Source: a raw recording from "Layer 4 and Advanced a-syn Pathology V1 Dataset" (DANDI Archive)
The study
Alpha-synuclein preformed fibrils, which seed Lewy-like aggregates, were injected into mouse primary visual cortex (V1), and neuronal calcium was imaged there in vivo months later. One group covers layer 4 at 3-6 months, another (Thy1-jRGECO1a mice) advanced pathology at 11-13 months.

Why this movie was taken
It is one of many runs collected to follow V1 activity; nobody chose it for what it shows. Live Thy1-jRGECO1a mouse 1127, 12 months after injection; the file does not say whether it got fibrils or was a control. Two-photon imaging of jRGECO1a, a red calcium indicator in excitatory neurons that brightens when they fire; it does not label aggregates. The run is labelled DG, read as drifting gratings; stimulus times are not stored. Left: fluorescence, fixed contrast. Right: same field, dF/F above each pixel's 30th percentile in this clip, 0% (black) to +36% (white); fine speckle is noise, embossed edges are tissue motion. Excerpt: raw frames 821-1420 of 1500 at 10 Hz, 4 averaged per frame (0.4 s), 150 frames, 0-59.6 s. Frames were rigidly aligned and smoothed in space and time, so brief events are blurred. Bleaching is not corrected. Spatial scale is not recorded; orientation may be rotated or mirrored.

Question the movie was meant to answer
During a visual stimulation run, does calcium signal in this V1 field change, and if so where, when and in how many places?

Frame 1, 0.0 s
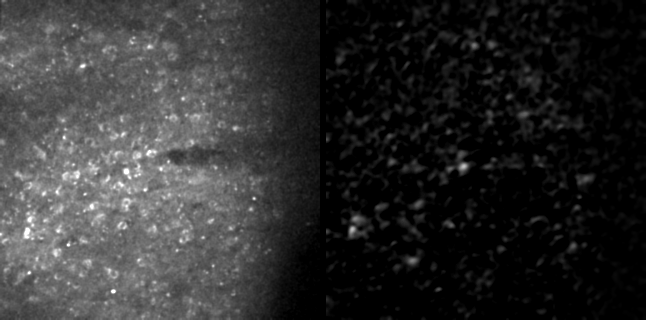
The tissue is primary visual cortex in a living mouse, where excitatory neurons carry jRGECO1a, a sensor that brightens when calcium binds its calmodulin domain. Spikes open voltage-gated calcium channels, and pumps and buffers then clear the calcium over hundreds of milliseconds, so each transient is a slowed echo of firing. Many cell bodies appear as rings because the sensor fills the cytoplasm and is largely kept out of the nucleus. The haze between them is probably dendrites and axons, and the elongated dark gap is probably a blood vessel, which carries no sensor. Small, steadily bright specks could be processes, filled cells or, in an old Thy1-jRGECO1a brain, sensor or lipofuscin held in lysosomes; brightness alone does not mean activity, nor does it mark synuclein aggregates.

In V1, gratings typically drive the subset of neurons tuned to their orientation and direction, so the run tests which cells respond and whether they do so together. Right now the network is mostly near its resting calcium level. Only a few sites rise modestly above baseline: one beside the vessel's end, a small cluster among bright cells away from the dim side, and one farther below. These are probably a few somata with recent firing, though whether a grating was showing is unknown.

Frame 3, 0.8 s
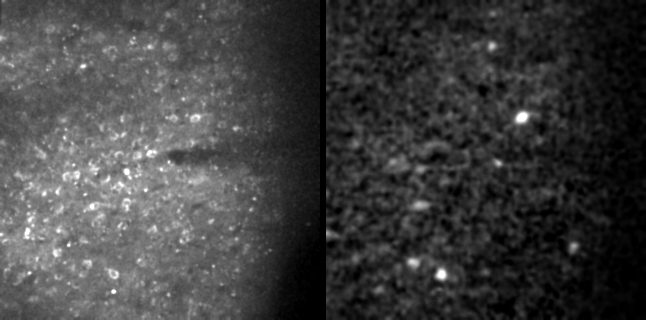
A sparse, scattered set of excitatory neurons has begun firing, while most of their neighbours stay near rest. One ring-shaped soma on the far side of the vessel is already up at 0.4 s and reaches the top of the dF/F scale by 0.8 s. Another, among the lower cells, starts later and climbs as high, so it is probably still adding calcium faster than its pumps remove it. Its neighbour, already raised at the start, strengthens too, while a cell toward the dim side peaks at 0.4 s and then falls. The earlier sites beside the vessel and in the bright cluster fade, as expected when firing stops and calcium is cleared.

Active cells lie among quiet ones, which fits mouse V1, where differently tuned neurons intermingle; a shared grating or spontaneous firing could explain the near-coincidence. The haze also lifts slightly everywhere, perhaps from neuropil input, though the outlined vessel edge shows that tissue motion contributes.

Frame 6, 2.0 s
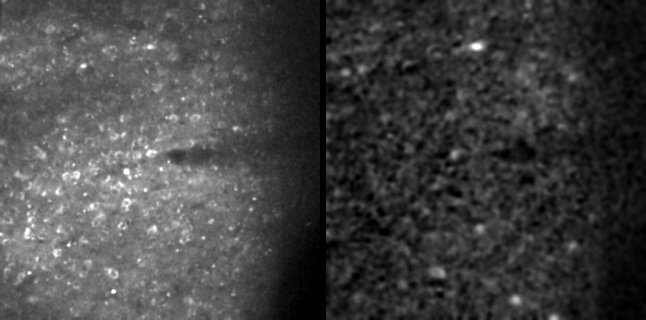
The active set is turning over: the first neurons stop firing and clear their calcium while a few others, well apart, take their turn. The soma beyond the vessel is still high at 1.2 s, falls sharply by 1.6 s and is near rest at 2.0 s. The strong lower cell stays at the top of the scale through 1.6 s before dropping, so it probably fired longer; its weaker neighbour fades earlier.

Meanwhile a soma between the vessel and the lower cells starts at 1.2 s, peaks at 1.6 s and is already declining. A compact bright body far above the vessel switches on by 1.6 s and stays high, so at least one such speck seems to be responsive rather than inert deposit, though motion could add to it. Two sites low in the field rise last.

Staggered onsets argue against one synchronous network burst. They fit differing tuning or spontaneous firing equally well. The vessel's darkening probably reflects tissue motion.

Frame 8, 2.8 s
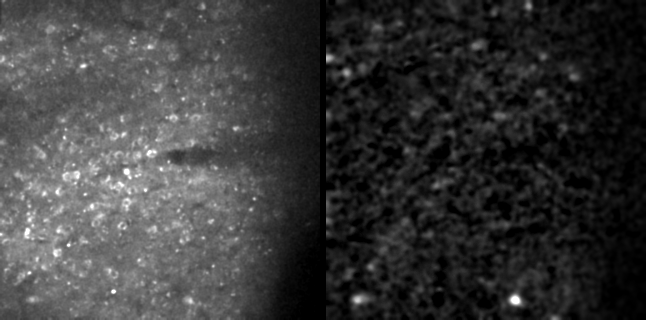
Firing passes to another few neurons while the surrounding network settles toward rest. Of the two sites low in the field that were rising last, one keeps climbing, reaches the top of the scale by 2.4 s and is still there at 2.8 s, so calcium entry is probably keeping pace with clearance. A second soma, at the same level but far across the field, appears at 2.4 s and stays raised. The compact body far above the vessel declines slightly, then drops steeply by 2.8 s; this rise and fall strengthens the case that it is a calcium-responsive cell or process rather than inert deposit. The strong lower cell's remaining signal is gone by 2.4 s, and the soma by the vessel's end fades by 2.8 s.

The haze also begins to dim broadly by 2.8 s. Falling neuropil activity would explain this, since many axons and dendrites share input and are pooled in the haze, but so far the decline is small and a slight shift in focus could add to it.

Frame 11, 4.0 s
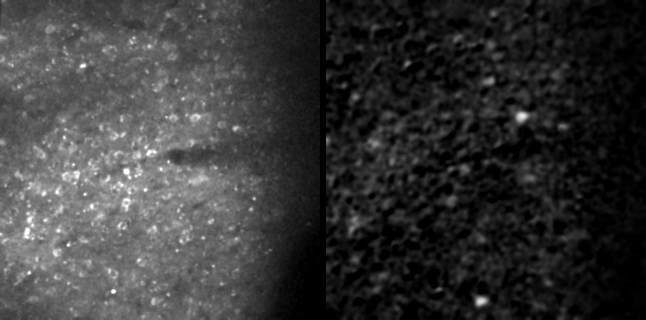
Activity passes to a new low-lying neuron and back to one that has already fired, as the previous pair clears its calcium. The two low somata that were firing at 2.8 s are already weaker at 3.2 s. By 3.6 s the far one is gone and the stronger one is close to rest, so their firing had probably ended. Another cell, a short way from the stronger one on its brighter-tissue side, is up by 3.6 s and stronger at 4.0 s. The ring-shaped soma just beyond the vessel, the one that peaked at 0.8-1.2 s and was at rest by 2.0 s, follows the same course. Its ring brightens again in the raw fluorescence, so this is a second bout of calcium entry about 3 s after the first, not slow decay.

Their similar timing could reflect shared tuning, or chance among spontaneously active cells. A weaker, diffuse rise just below the vessel is probably an out-of-focus cell or local neuropil.

The haze sinks across the whole field at 3.2-3.6 s and returns at 4.0 s, when embossed texture shows some tissue motion. Steady bright specks keep their brightness through the fall, which a general loss of focus or light would not allow, so a brief lull in neuropil activity is the likelier reading.

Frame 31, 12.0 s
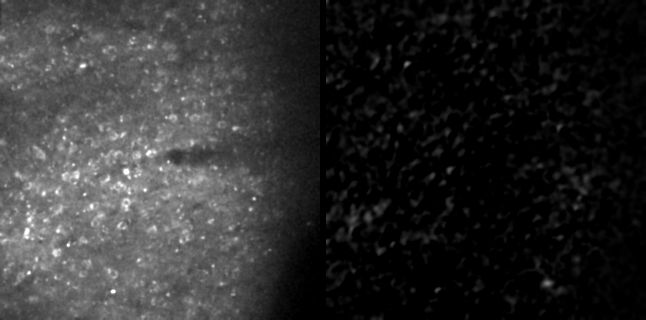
The network goes through its largest activation so far, falls almost silent, and fires again about 4 s later. The soma beyond the vessel stays strong to 4.8 s. The ring-shaped low soma and then a cell beyond the vessel's end lead the new wave, saturating by 4.8 and 5.2 s. By 6.0-6.4 s about a dozen sites are strongly active at once, including two low-lying cells, the compact body and another soma far above the vessel, and one cell on the dim side. The low soma that ended the first wave at 2.8 s is again late, holding the top of the scale to 6.8 s.

By 7.2 s nearly all have cleared. At 9.6-10.8 s a smaller group fires, with a soma in the bright tissue up at 10.0-10.4 s and the same late low soma holding to 10.8 s; it is close to rest by 12.0 s.

Haze swells with both groups, to about 11% and 8% dF/F, and sinks at about 3.4, 7.4 and 11.6 s. Repeated drops 4 s apart, with early and late cells keeping their order, suggest an external pacemaker such as the gratings. Steady specks do not dim as the haze collapses, which argues against focus or blood absorbing light and favours pooled neuropil activity.

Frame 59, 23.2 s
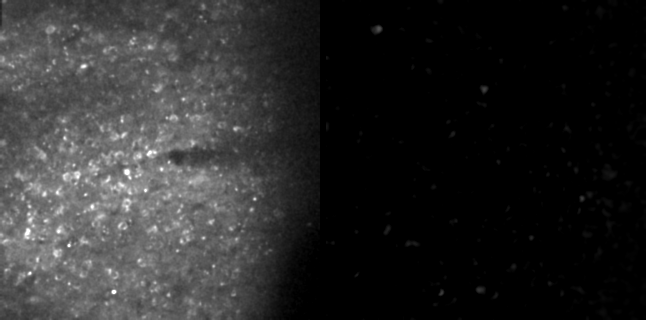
Three fuller waves of firing, about 4 s apart, have crossed the network, and the last is nearly cleared. At 14.0-14.4 s the late low soma and a low-lying cell saturate with several weaker ones. At 18.0-18.4 s about ten scattered sites are strong, including the late low soma again, two cells well above the vessel and one in the bright tissue. At 22.0-22.4 s a soma far above the vessel reaches the top of the scale, joined by a nearer upper soma, also active at 14.4 and 18.4 s, and by the late low soma. The far soma brightens in the raw fluorescence at 22.4 s and has faded by 23.2 s, supporting real calcium entry.

Between the last two waves, one cell just below the vessel's end fires almost alone from 20.0 to 20.8 s, with weaker neighbours above and below the vessel at 20.0 s, so activity is not confined to the main waves.

Haze rises with each, near 14, 18 and 22 s, and more weakly at 16 and 20 s. The same cells returning late in successive cycles while others change fits repeated shared input reaching differently tuned neurons. Haze falls sooner than the upper somata after 22.4 s; pooled, weaker signals may simply clear first, though steady specks dim slightly here too, so focus could contribute.

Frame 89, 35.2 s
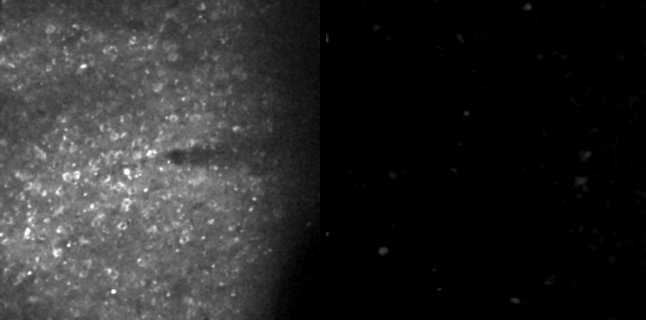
The network has fired in a run of waves and is clearing its calcium again. The fullest of these peaks at 26.0-26.4 s, when about a dozen sites are strong: three low-lying somata, a cell in the bright tissue, the compact body far above the vessel and several between, under haze near 10% dF/F. It is over by 27.2 s. Another set then fires at 28.4-28.8 s, mostly in the middle of the field, followed by the compact body and low cells at 30.4 s. After near-rest at 31.6 s, haze and a low cluster rise by 32.8 s, and at 34.4 s three low cells and several upper ones are strong. By 35.2 s almost everything has cleared.

The two upper somata that fired together near 22.4 s are active together again at 34.4 s, with the late low soma as a partner both times. The nearer upper soma and the low one fire late in many cycles, so it is the far soma's choice of cycles that is selective, as tuning would predict.

The strongest haze still comes in cycles of about 4 s, peaking near 26, 30 and 34 s with smaller rises between. Its collapse after 34.4 s leaves steady specks undimmed, so falling neuropil activity explains it better than focus or blood absorption.

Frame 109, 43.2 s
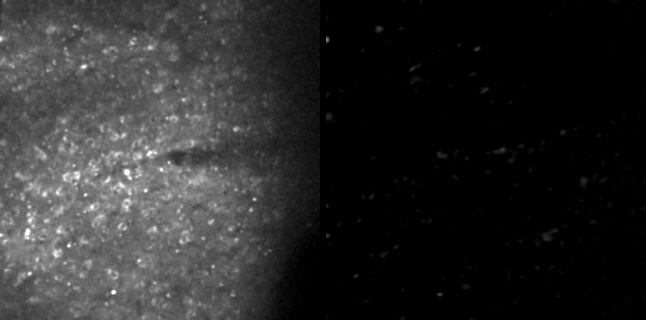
The network completes two more waves of firing, each with early and late cells, and falls quiet between and after them. A ring-shaped soma low in the field rises from 36.0 s and saturates by 37.2-37.6 s; its immediate neighbour takes over at 38.0-38.4 s, together with the late low soma, the compact body and the nearer upper soma, as haze reaches about 8% dF/F. All are near rest by 39.2 s.

The ring-shaped soma then starts again at 39.6 s, reaches the top of the scale by 40.0 s and holds until about 41.2 s. Its ring also brightens in the raw fluorescence, so it probably fired repeatedly rather than once. As it fades at 41.6 s, a cell just beyond the vessel's end peaks; it is not the cell below that end which fired at 20 s. By 42.4 s that cell has settled, and three sites far above the vessel and the late low soma are up; they are nearly gone at 43.2 s.

Haze spans both waves while the active cells change, as pooled neuropil input would. Repeating the hand-over from early to late cells in consecutive cycles points to a structured stimulus with two effective moments, perhaps motion onset and later offset, though arousal is not excluded. The dim side's dip at 41.2 s and the embossing show that some tissue motion is present too.

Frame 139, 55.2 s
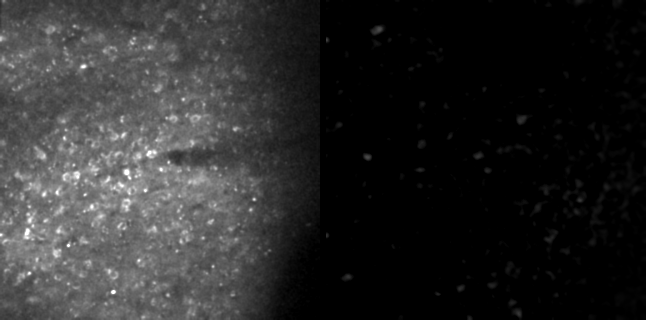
After a quiet spell of nearly 2 s, the network resumes firing in waves about 4 s apart, the last of which has now nearly cleared. From 43.2 to 44.8 s almost no cell is active. At 45.2-45.6 s the cell just beyond the vessel's end and a low soma fire, then low-lying neighbours take over at 46.0-46.4 s with the late low soma. The next wave runs from 48.4 to 50.4 s: a cell below the vessel leads, the ring-shaped low soma follows at 49.6 s, and two low cells and one far above the vessel are strong at 50.0-50.4 s, under haze near 8% dF/F.

From near-rest at 51.6 s, haze lifts by 52.8 s with two sites above the vessel and a low-lying pair. By 54.4 s a second set is up: the soma far above the vessel, the late low soma, the vessel-end cell and several between. The far soma also fired strongly at 42.4 s, so it is recruited repeatedly.

Each wave again has an early set and a late set under one rise in background. Haze drops by 54.8 s while the somata stay raised, so their signal is not merely a field-wide brightness change. Steady specks hold through that fall, so focus or blood absorption need not be invoked; stronger somatic calcium loads may simply take longer to clear.

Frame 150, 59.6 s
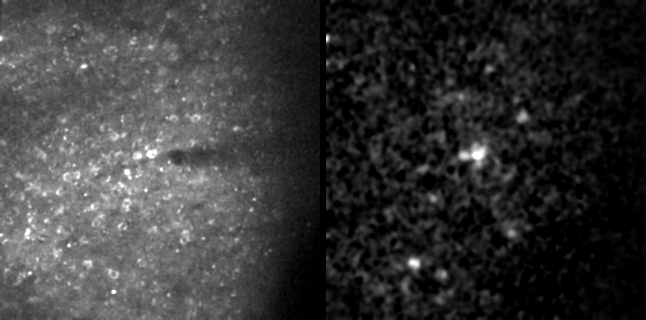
Individual neurons are being recruited again within seconds, and the clip ends with several of them loaded with calcium. From near-rest at 55.2 s, a low-lying soma and its neighbour rise by 56.8 s. The first is at the top of the scale at 57.2-57.6 s, with a site well above the vessel and raised haze, and has largely cleared by 58.8 s, when its neighbour is the strongest low cell. By 59.6 s it is strong again, so it probably fired a second bout rather than decaying slowly.

The vessel-end cell, weakly raised from 57.6 s, is now at the top of the scale with the soma beside it. Both brighten in the raw fluorescence, by about a quarter relative to the surrounding tissue, which favours real calcium entry over motion. Shared input could drive this pair, but the neighbour fired without the vessel-end cell at 5.2-6.0 s and the vessel-end cell without it at 41.6 and 45.2 s, so the two are not tied together.

Across the clip, sparse, shifting sets fire at many sites, in waves 4 s apart and with many cells keeping to one part of the cycle. Such timing makes pacing by the visual stimulus likely, although without stimulus times no single response can be assigned to a grating. Nothing here reveals synuclein pathology.

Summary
Excitatory neurons in V1 admit calcium when they spike, jRGECO1a brightens, and pumps then clear the load, so each transient is a delayed echo of firing. Here, scattered neurons fired for about a second or two in waves that came every 4.0 s. The fullest waves peaked near 6, 18, 26 and 28.5 s, with others near 2, 10, 14, 22, 30, 34, 38, 42, 46, 50 and 54 s. Between them, near 3.5, 7.5, 11.5 s and onward to 55 s, the field came close to rest.

Each cycle has an early set and a late set of cells. The soma beyond the vessel and the ring-shaped low soma tend to fire early; the compact body far above the vessel and the late low soma tend to fire about 2 s later, the last of these in nearly every cycle. Different cells join in different cycles.

The background swells and sinks with the waves. It rises in proportion to the tissue's own brightness, not by a fixed amount as screen light would, and steady specks barely change as it falls, so loss of focus or of light is not the main cause. Pooled neuropil activity is the best reading; in other mice, V1 neuropil responds to gratings more reliably than single somata do (PMC5519560). No frame shows synuclein pathology.

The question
Largely answered. Calcium signal changes at about 80 distinct sites that at least once rise 13 percentage points above the field's median, spread above, beside and below the vessel. Up to 14 are that strong at once, and none to three in the quiet gaps. The dim side contributes little that can be read. The best view of where is 6.0-6.4 s; of rest, 12.0 and 43.2 s; of single cells, the two low somata at 2.8 s and the vessel-end pair at 59.6 s, which also brighten in raw fluorescence.

The gratings probably set the timing. A second grating run of this mouse has the same 4.0 s rhythm, and a spontaneous run of another mouse has none, although that mouse shows a weaker 4 s rhythm in a grating run. Each cell's tuning, and which part of the stimulus drives it, cannot be decided without stimulus times.

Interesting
1. Cells keep to one part of the 4 s cycle. The early and late groups could be responses to the start and end of a grating, or to a still grating and then its motion. Confidence is high in the timing, low in the cause. Test with stimulus logs, blank trials and gratings of other durations.

2. Participation varies between cycles and may repeat every eighth one. The soma far above the vessel is strong at 22.4 and 54.4 s, with weaker turns at 34.4 and 42.4 s and fainter signals at 2.4 and 10.4 s. Across cells, a match at 32 s is weak here and clearer in the second run of this mouse. Eight directions shown in a fixed order would do this. Confidence is low, since the clip holds fewer than two such repeats. Test with the stimulus order and longer runs.

3. Bright specks differ. The compact body far above the vessel rises and falls in many cycles, while one low in the field shows no clear transient, only faint bands that probably come from tissue shifts. The second may be sensor held in lysosomes, as reported in these mouse lines (PMC6181368), or lipofuscin. Confidence is moderate that they differ, low on identity. Test with spectral imaging and post hoc staining for lysosomes and phosphorylated synuclein.

